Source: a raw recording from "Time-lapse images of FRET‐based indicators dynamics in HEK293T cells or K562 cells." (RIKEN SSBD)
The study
Clustered protocadherins are cell-surface adhesion proteins involved in neuronal self-recognition. Two separately transfected populations of live human HEK293T cells were mixed and imaged 24 h later. Here one expresses mouse protocadherin γB2 with the FRET donor mTurquoise2 in extracellular domain EC1, the other γB2 with the acceptor Venus in EC5; both lack the intracellular domain and have optimized linkers.

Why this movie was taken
It is one of a set of contact close-ups comparing original with optimized linkers and matched with mismatched pairs; this is a matched pair. Venus is bleached locally; in this assay, donor brightening in the bleached spot would indicate FRET there. Top, cyan: donor (405 nm excitation). Bottom, yellow: acceptor excited directly at 515 nm, not a FRET channel. Same 27.6 x 7.2 µm field, one confocal plane, 60x, 0.046 µm per displayed pixel (raw 0.138). 60 frames, about 1.06 s apart, 0 to 62.4 s. The pulse falls between frames 10 (9.5 s) and 11 (10.6 s), aimed at an undrawn 2.8 µm circle about 26% from left and 42% from top of each panel. Lightly smoothed, fixed contrast per channel, no drift or fading correction; brightest donor pixels saturate. Temperature unknown.

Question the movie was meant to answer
Does donor or acceptor signal change in and around the targeted spot after the pulse, and if so how, when and where?

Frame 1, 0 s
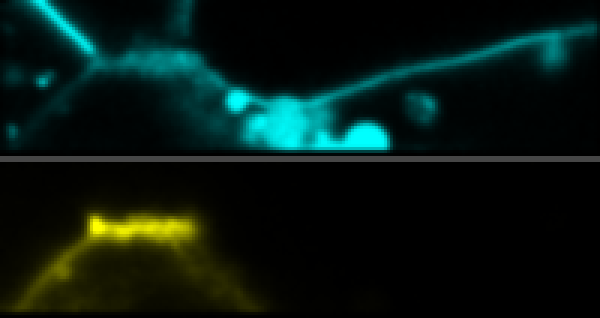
Two HEK293T cells are probably holding each other through γB2 protocadherin. In the crystal structure of γB2's own ectodomain, EC1-EC4 of one molecule pair head-to-tail with EC4-EC1 of its twin (PMC5106212); across a cell contact this should bring mTurquoise2 in EC1 near Venus in the partner's EC5. Neither construct has an intracellular domain, so any pairing reports on the ectodomains; in other work, that domain holds protocadherins inside the cell (PMC4660814).

The Venus cell has concentrated its protein in a strip about 5 µm long where it meets donor membrane, leaving its flanks much fainter, as expected if trans binding traps diffusing γB2. Donor lies along the same strip, so both partners are in place. At least three donor cells seem to surround it: one faces the strip, one lies beside the near flank with small puncta, and one beside the far flank holds very bright round bodies, probably intracellular or vesicular stores, where Venus is barely detectable.

Donor at the strip peaks at about half the level of the straight membrane beside it, which seems to be a border between two donor cells with no Venus. The strip is also about twice as broad, so donor per length is similar. A tilted membrane therefore explains part of the difference; quenching by Venus may add to it, but overlap alone cannot prove nanometre proximity. The pulse, aimed at the strip's middle-to-far part, will test this: destroying Venus should brighten donor there if FRET is occurring. For now, this is the unbleached baseline.

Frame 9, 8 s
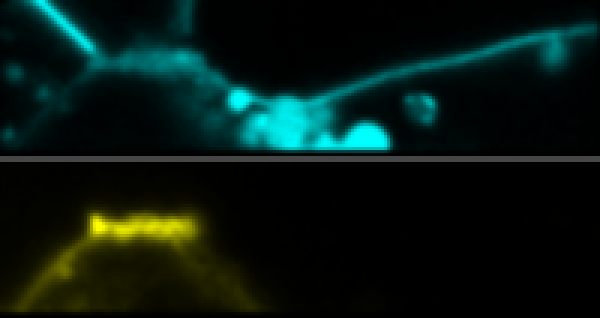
The γB2 contact holds steady through the unbleached baseline. Venus keeps the same uneven distribution along the strip, with its dense near end, and donor there slips by only about 5%, the opposite of unquenching. Routine imaging is therefore not visibly bleaching Venus or releasing donor. A stable pattern fits a retained adhesive assembly, but molecules could still be exchanging within it at steady state.

The visible movement is in small puncta of the donor cell beside the near flank. One drifts about 0.5 µm toward that flank, mostly after 3 s, then dims abruptly between about 4 and 6 s. It is probably a trafficking vesicle leaving the focal plane; these frames show no fusion. In the separate donor cell beyond the far flank, a hollow body shifts slightly, its rim-like signal suggesting γB2 in a vesicle membrane.

One refinement: the near flank also carries faint donor, including at a small bump shared with Venus, so the contrast with the strip may reflect strong versus sparse accumulation rather than contact versus no contact.

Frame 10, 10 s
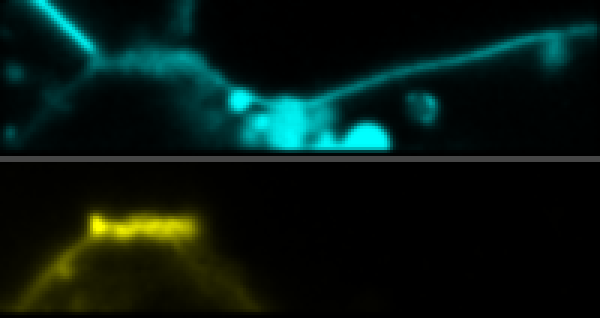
The γB2 contact is still at its unbleached baseline. Venus along the strip keeps its dense near end and even far part, with no gap at the target, so this frame precedes the pulse. Donor in the strip shows no brightening beyond frame-to-frame flicker. That makes this the last reference: a lasting donor rise in the bleached spot after the pulse could be credited to losing Venus rather than to drift or membrane movement already under way.

The neighbouring donor cells stay active inside. In the one beside the near flank, a faint punctum is no longer at its 8 s position, and a diffuse donor patch now lies about 0.6 µm away, on the flank close to the small Venus-bearing bump. This is probably a γB2 vesicle moving toward the membrane or slipping out of focus; delivery to the surface is possible but not shown. In the other, beyond the far flank, the hollow body and the bright stores shift only slightly, with no visible exchange with the contact.

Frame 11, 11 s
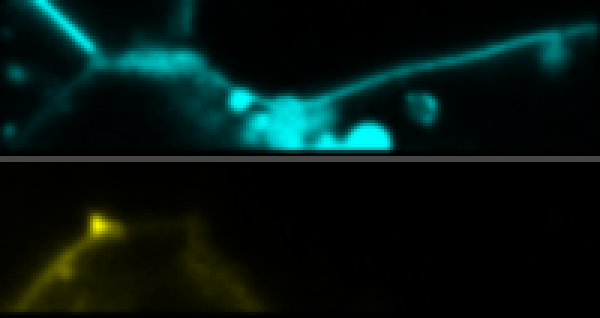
The γB2 contact now shows the response expected of FRET. The pulse has destroyed about 90% of Venus fluorescence over the middle and far part of the strip, about 3.5 µm, and mTurquoise2 brightens by about 35% along that same stretch in the first frame afterward. The dense near end loses only about a fifth of its Venus, and donor beside it rises by just a few percent. The straight membrane away from the contact does not rise, so a general change in illumination or focus is unlikely.

Donors there were probably losing energy to Venus on the partner's EC5, which puts the two fluorophores within nanometres and supports trans pairing of γB2 ectodomains. In other work, yellow light can brighten cyan donors by 10-15% without any acceptor, and bleached YFP sometimes leaves a cyan-emitting product (PMC3072413). In two mismatched contacts of this series, bleached the same way, donor rose by only 1-2%, so neither effect is likely to explain this step.

Unquenched donor still peaks below the straight membrane but is spread over a band about twice as broad, so membrane tilt, rather than scarce donor, probably accounts for the rest of the earlier difference. Venus has not visibly refilled the gap within about a second.

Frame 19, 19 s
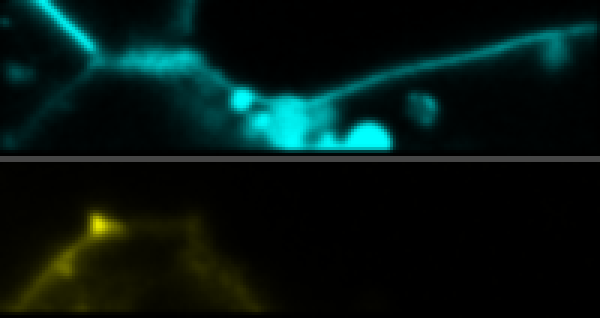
The γB2 contact holds its unquenched state because almost no fluorescent Venus returns to the bleached strip. mTurquoise2 stays bright there through 19 s, with no decline beyond flicker, while the straight membrane nearby keeps its level. A lasting donor rise fits lasting acceptor loss, although a stable Venus photoproduct trapped in the contact would persist too.

Venus in the gap creeps from about 10% to 13-14% of its starting level, a thin, faint line no brighter than the flanks. This could be a few unbound γB2 molecules diffusing in, or some Venus recovering from a reversible dark state. The dense near-end cluster tapers into the gap over about 1 µm, and this border does not broaden. Freely diffusing membrane proteins would typically blur such an edge over several seconds, so most Venus-γB2 is probably held by trans pairing and cis assembly, exchanging slowly. The related γB4, also without its intracellular domain, builds ordered arrays between HEK293 cells from such pairings (PMC11830823).

In the donor cell beside the near flank, a small punctum fades, probably leaving the focal plane. The large stores in the donor cell beyond the far flank barely change.

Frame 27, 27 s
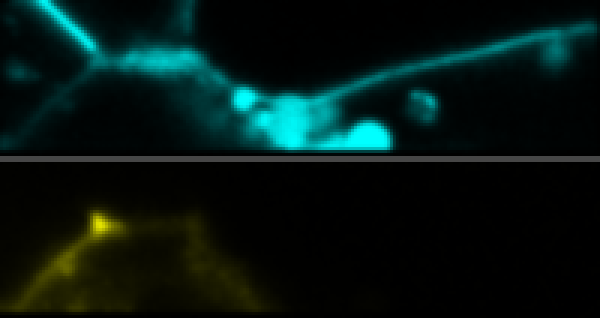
The γB2 contact keeps its post-bleach state about 17 s after the pulse. mTurquoise2 stays bright along the bleached strip with only frame-to-frame flicker, and Venus there remains a thin line about as faint as the flanks. No measurable return of quenching accompanies this near-absence of fresh acceptor, as the FRET reading predicts. The dense Venus cluster at the near end still tapers into the gap over the same short distance, strengthening the case that most partner molecules are held in place rather than exchanging within seconds. A limited supply of mobile Venus-γB2 on the faint flanks could also slow refilling.

The clearest movement is in the donor cell beyond the far flank: a small bright body between two large γB2 stores drifts roughly 0.4 µm toward the larger one by 24 s, then flattens into a smooth bridge. This may be docking or fusion, but the signal is saturated, and slipping out of the plane would look the same. It happens several micrometres from the contact, in a cell that probably does not form it, and the contact shows no associated change.

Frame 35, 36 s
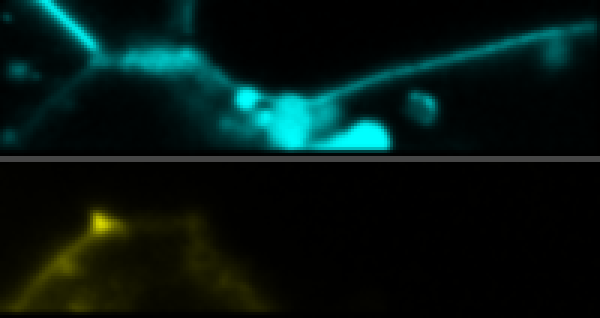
The γB2 contact remains in its post-bleach state about 26 s after the pulse. mTurquoise2 is still bright along the bleached strip, varying only by flicker, and Venus remains a thin line about as faint as the flanks. Each extra second without visible refilling favours trans-held partners with slow exchange, although so few mobile Venus-γB2 molecules may be available that refilling would be hard to see. The near-end Venus cluster keeps its border without broadening and has dimmed by less than a tenth since the pulse, so routine imaging is probably bleaching little acceptor.

Activity continues in the donor cell beyond the far flank. The γB2 bridge beside the larger store now reads as a continuous sloping shoulder, but a small bump shows through it at 29 and 33 s. This weakens the earlier suggestion of fusion: a body pressed against the store and shifting in depth would explain it as well. A faint donor patch on the Venus cell's far flank sharpens by 36 s, and a faint Venus spot appears about 0.3 µm from it at about the same time. Both may be vesicles, or a membrane fold shared by the two cells, entering the focal plane; the pairing could also be chance.

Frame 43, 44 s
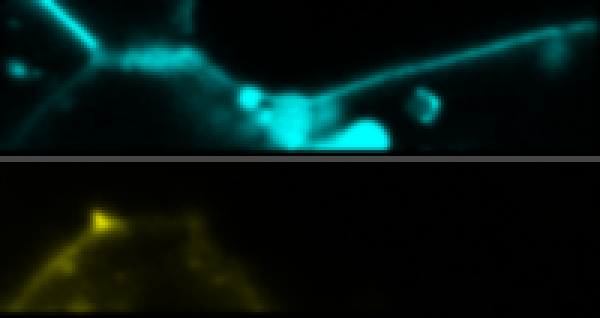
The γB2 contact stays unquenched about 34 s after the pulse: mTurquoise2 remains bright along the bleached strip and Venus there is still a thin, faint line, with neither changing beyond flicker. The near-end Venus cluster keeps its border with the gap without broadening, so the retained, slowly exchanging assembly remains the best reading.

Both partners' cells are moving γB2 elsewhere. In the donor cell beyond the far flank, the hollow body moves about 0.2 µm away from the large stores, and between 41 and 44 s its rim sharpens into a crescent around a dark centre. That strengthens the idea that γB2 lies in the limiting membrane of a large vesicle, perhaps an endosome, which probably turned or shifted into the focal plane. The donor patch on the Venus cell's far flank blurs away again, and a punctum in the donor cell beside the near flank brightens by about half.

The Venus cell shows its own small puncta, one in its interior from about 40 s and one on the far flank at 44 s. These are probably vesicles carrying Venus-γB2 into the focal plane, several micrometres from the bleached gap.

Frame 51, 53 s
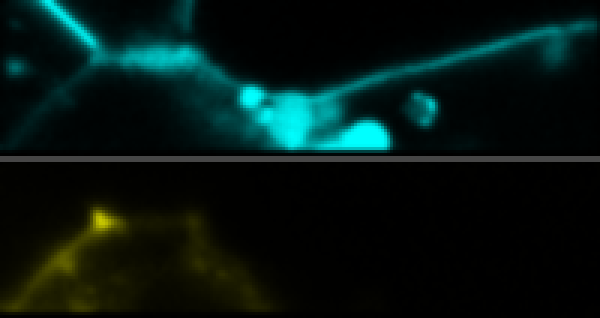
The γB2 contact shows no visible change through 53 s, about 43 s after the pulse. mTurquoise2 stays bright along the bleached strip, while Venus there remains a thin line about as faint as the flanks. The surviving near-end Venus cluster still tapers into the gap without broadening. Lasting acceptor loss with lasting donor unquenching continues to fit FRET between trans-paired ectodomains, with partners exchanging slowly or few mobile replacements available. The steady traces alone cannot separate those two limits on refilling.

Inside the Venus cell, a punctum along the far flank flares at about 49-51 s, to roughly twice the local contrast there before, and then fades, while a second stays visible farther along that flank. These are probably Venus-γB2 vesicles passing through the focal plane; no refilling of the gap follows. In the donor cell beyond that flank, the hollow body shifts about 0.2 µm deeper into the cell and back toward the stores, and its crescent opens into a patchier, ring-like rim. That still suits γB2 in the membrane of a large vesicle that is jostling or turning, with no directed transport to the contact. The punctum in the donor cell beside the near flank dims, probably leaving focus.

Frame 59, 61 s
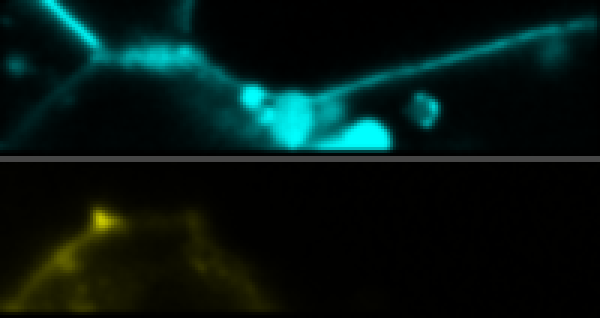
The γB2 contact keeps its post-bleach state to the end of this interval, with fluorescent partner still missing about 51 s after the pulse. mTurquoise2 remains bright along the bleached strip, somewhat patchy but within flicker, and Venus there is still a thin line no brighter than the flanks. The near-end Venus cluster keeps its border with the gap without broadening. Most Venus-γB2 in the contact therefore either stays bound for tens of seconds or has too few mobile replacements.

Overall, the donor response was one step, local to the acceptor loss and sustained, as expected if trans-paired ectodomains had been transferring energy. Two mismatched contacts of the series, bleached the same way, barely brightened, which argues against a Venus photoproduct as the main cause; an acceptor-only contact would test it directly.

The Venus cell keeps a few small puncta along its far flank and in its interior, brightening and fading within seconds, probably γB2 vesicles moving through focus. In the donor cell beyond that flank, the hollow body's rim stays brightest on the side away from the large stores, so γB2 probably sits unevenly in that vesicle's membrane. Neither brings visible exchange with the contact.

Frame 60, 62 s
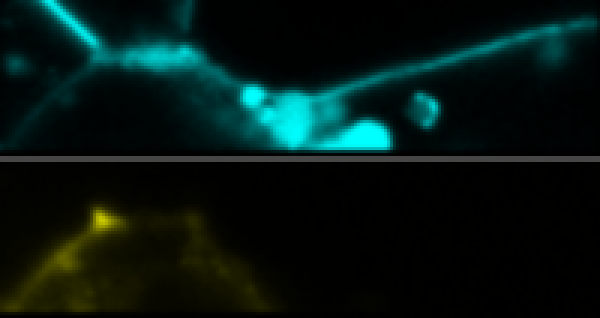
The γB2 contact does not visibly change in this last second, and it ends the movie about 52 s after the pulse still unquenched. mTurquoise2 stays bright along the bleached strip, Venus there remains a thin line about as faint as the flanks, and the near-end Venus cluster keeps its place, with differences no larger than flicker.

Since the pulse, the donor strip and the surviving Venus cluster have shifted the same way, by about 0.2 and 0.3 µm, while keeping their extent. The two membranes therefore moved together and have not visibly separated. Bleaching probably silenced the Venus fluorophores while leaving their γB2 ectodomains bound. Dark partners that still occupy the binding sites would also help explain the poor refilling, since fresh Venus-γB2 could enter only as they let go.

The large stores and hollow vesicle of the donor cell beyond the far flank hold still too, with no visible delivery to the contact.

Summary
Matching γB2 ectodomains on separately transfected HEK293T cells meet here. In γB2's own crystal structure, EC1-EC4 domains pair head-to-tail (PMC5106212), which should bring donor in EC1 close to Venus in EC5. From 0 to 9.5 s, Venus-γB2 was concentrated in a strip about 5 µm long facing donor-bearing membrane, with sparser flanks, as expected if trans binding traps diffusing protein. By 10.6 s the pulse had removed about 90% of the Venus signal from about 3.5 µm of the strip, and mTurquoise2 rose by about 35% along the same stretch. Donors there had probably been passing energy to Venus across trans pairs.

Through 62.4 s, donor stayed bright and Venus barely returned. The surviving cluster at the near end kept a border that did not broaden and dimmed by roughly 15% after the pulse, and the two membranes shifted together by 0.2-0.3 µm without separating. The γB2 ectodomains therefore probably stayed bound after their Venus went dark. γB2-bearing bodies shifted or passed through focus in the neighbouring donor cells, and from about 34 s small Venus puncta appeared in the Venus cell, with no visible delivery to the contact.

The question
Yes: both signals change. Venus falls to about a tenth in the targeted part of the strip and donor rises by about 35% over the same stretch, both between frames 10 (9.5 s) and 11 (10.6 s). Both changes last to 62.4 s; Venus in the gap recovers only to 12-14% of its starting level. Donor beside the surviving Venus rises by only a few percent at the pulse and the straight membrane not at all, which argues against a general illumination or focus change.

The movie answers when and where clearly. Two mismatched contacts of the same series lost more than 80% of their Venus to the same pulse, yet donor there rose by only 1-2%, while another matched contact rose by about 40%. That makes FRET across matched trans pairs the best reading and leaves little room for a cyan-emitting Venus product or light-activated donor. An acceptor-only contact would still be the direct test.

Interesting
1. The border of the bleached Venus gap, tapering over about 1 µm, does not broaden for about 52 s. Most γB2 may be held by trans pairing and cis assembly, with dark partners occupying the sites. I am moderately confident of slow exchange, but scarce mobile protein could also limit refilling. Longer recovery movies comparing contacts with free membrane, and cis- or trans-interface mutants, would test this.

2. Venus-γB2 is densest at the near end, where the border between two donor cells seems to meet the Venus cell, yet donor is dim there. Strong quenching, an excess of Venus or membrane geometry could explain this. Confidence in the cause is low, because the pulse removed only about a fifth of the Venus there. Bleaching that corner and taking z-stacks would separate these.

3. The bright stores and hollow vesicle carry at most a trace of Venus signal, and they seem to lie in a donor cell other than the one facing the strip. They are probably that cell's own biosynthetic or endocytic γB2 rather than partner protein pulled across the contact. I am fairly sure of the near-absence of Venus signal, but acidic compartments can dim Venus. Organelle markers, surface-only labelling and a pH-tolerant acceptor tag would identify their origin.

